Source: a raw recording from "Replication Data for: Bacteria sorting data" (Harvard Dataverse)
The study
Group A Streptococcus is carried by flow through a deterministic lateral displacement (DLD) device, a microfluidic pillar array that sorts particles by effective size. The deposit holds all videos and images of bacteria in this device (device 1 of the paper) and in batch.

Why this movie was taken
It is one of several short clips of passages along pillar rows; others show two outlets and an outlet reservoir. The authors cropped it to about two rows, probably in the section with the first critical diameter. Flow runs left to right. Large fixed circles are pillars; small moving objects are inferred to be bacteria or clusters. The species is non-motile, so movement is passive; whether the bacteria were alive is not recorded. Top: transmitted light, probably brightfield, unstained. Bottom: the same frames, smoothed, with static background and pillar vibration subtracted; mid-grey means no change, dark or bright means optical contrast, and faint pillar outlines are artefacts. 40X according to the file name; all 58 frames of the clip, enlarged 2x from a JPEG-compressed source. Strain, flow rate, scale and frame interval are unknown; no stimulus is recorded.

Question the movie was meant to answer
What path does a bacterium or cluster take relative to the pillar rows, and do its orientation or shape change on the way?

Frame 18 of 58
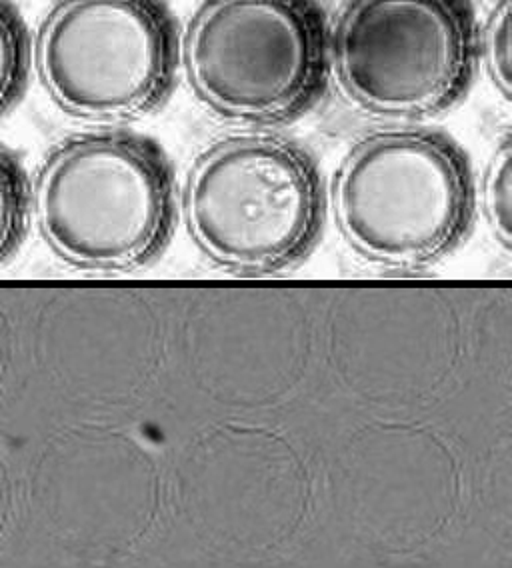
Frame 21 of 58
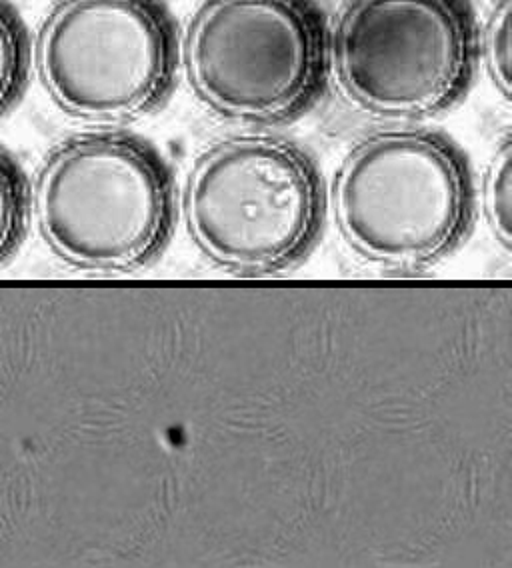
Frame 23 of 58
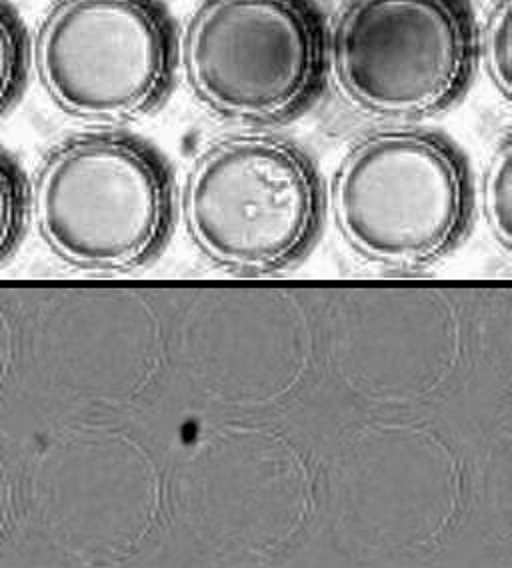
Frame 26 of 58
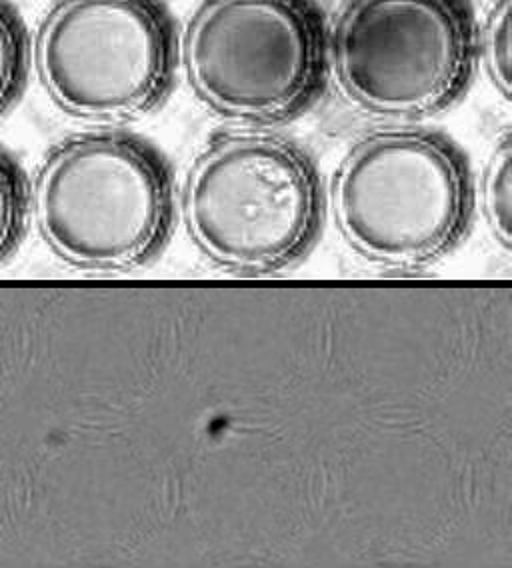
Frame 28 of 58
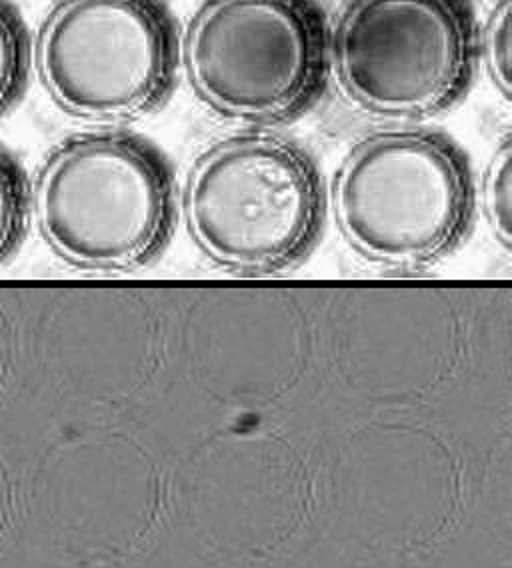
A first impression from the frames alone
The fainter unit speeds up from one pillar to the next while the chain slows, so the two converge in pace. Seen, by eye from the contact sheets: the fainter unit takes about 18-20 frames for its first pillar spacing (frames 17-20 to about 37-39) but only about 15 for the next (frames 36-38 to 51-54). Over the same interval the chain's travel time per spacing rises slightly (about 14 frames from the first mid-opening to the second, about 16 from the second to the third). A change in pump flow would move both the same way, so opposite changes argue against one. The fainter unit also sinks slightly less toward the lower row in its second opening than its first, after allowing for row tilt, but by a margin near the resolution limit. Inference: it crossed streamlines into faster fluid, either pushed outward from the pillar or drifting away from the floor or roof. That is the kind of sideways shift DLD needs, and it would answer part of the movie's question better than lane-keeping does. The earlier notes call it generally slower and miss the trend.

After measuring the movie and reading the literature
A lagging cell quickens between two pillars
In a pillar-array sorter, one faint bacterium or small cluster took about 19 frames to pass one pillar spacing and about 15 the next, after it shifted away from the slow fluid between two pillars, but why it sped up was not tested directly, and other objects sped up there too, mostly by less.

What is missing comes first. The flow field and depth were not measured, so no test here can show that the object crossed streamlines, and the whole finding rests on one faint object and one pair of pillar spacings.

The speed-up itself is real. The faint object took 17.6-20 frames for its first measured spacings and 15.0-15.2 for the next, shorter at 10 of 10 matched phases. Eight tracking variants agree, and planted spots of the same faintness return transit times within 0.12 frame. Enlargement, compression and background subtraction therefore do not produce it, though they blur positions beside pillars.

The contrast with the chain is half right. While the faint object gains, the chain slows, which argues against a pump change. But the chain was then at other pillars. Between openings 1 and 2 it too sped up, by 9% at early phases, though only at 17 of 27 phases overall. Its marked slowing is in opening 4, never reached by the faint object. Pace converges; the lag goes from 14.2 to 18.1 to 19.0 frames.

The first reader's own refutation test, a change shared by all units, is partly met. By mean, 6 of 6 units in four clips have a shorter second period (0.80-0.97), 4 of 6 at every measured phase. The faint object is the extreme.

The likeliest cause is ordinary: fluid low between pillars is slow. The object dipped to y 156 at 4.7 px/frame, then to 151 at 6.7, a net outward shift of 2.6-5.2 px depending on row tilt. Over 15 steps in six units, rising goes with quickening (Spearman 0.57, p 0.026, steps not independent). Several results count against height as the full answer. Sign agreement falls from 12 to 8 of 15 as the assumed tilt grows; in this field alone p is 0.15; across units the relation fails without the largest cluster. The object rose again into opening 3 without gaining speed, another faint unit rose and slowed, and speed over the pillar grew 23% at unchanged measured height.

Depth stays open: the object darkened by about 45%, which blank windows do not explain, but p is 0.06, the chain darkened 20%, and rotation could do it.

Slow near-post streams, bumping and depth profiles are described in PMC6915452; that leaves only this single-object timing as new. The source paper was not found and the record reports no speeds.

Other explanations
1. Place effect shared by units (spacing, debris, uneven array). For: 6 of 6 units have mean P2/P1 below 1, and on these same pillars 4 of 4 (0.80, 0.97, 0.85, 0.91); over the first lower pillar to the second, the chain's speed also rose 21%. Against: size differs greatly; two objects on the same pillars show no such rise over the pillar (+2%, -1%); chain 17 of 27 phases only. Likely contributes; about 20% as main cause.
2. Depth drift away from floor or roof. For: F's integrated darkness rose from 4832 to 6997 and 7287, and blank windows on the same pixels give only 51-177 (sd 728-911), so background does not explain it. Against: p 0.06 for opening 1 against 2, the chain's darkness also rose 20%, and rotation changes darkness. About 15% as main cause; not excluded as contributor. No depth test is possible here.
3. Pump-rate change: F gained while the chain did not in frames 38-53. Under 2%.
4. Tracking or compression error: planted control. Under 2%.
5. Pull between units: untested; the lag stabilises instead of closing. About 1%.

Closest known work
Nearest opened: PMC6915452 (passages), micro-PIV in a DLD array. Same: streams beside posts are wide because of no slip, bumping moves an over-critical particle to another streamline, flow speed is parabolic in depth. Differs: tracer flow field and beads; no transit times of one object from post to post. What is left as new is only the single-object measurement.
PMC12177873 (passages): theory of chromatography in slanted DLD lattices. Same: average velocity depends on size, with an initial transient before the periodic description. Differs: ensemble theory.
PMC4985627 (passages): gravity-driven 3D DLD. Same: locked and zigzag periodic paths from successive particle-obstacle collisions. Differs: driven by gravity, no such speed-up in the passages read.
PMC8951003, PMC10043002: abstracts in search results only, not opened.

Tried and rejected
Tracking noise (planted spots, eight variants). Repeated frames. Pump change. Background as the source of F's rising darkness (blank windows). A clean speed-height curve: fails without the large cluster and in this field alone. A single exact row tilt: first to second opening 0 to -1 px, second to third -1 to -4, second to third lower pillar about -5; heights after opening 2 are not trusted. Positions at pillar rims (frames 29-32, 46-49) are poor.

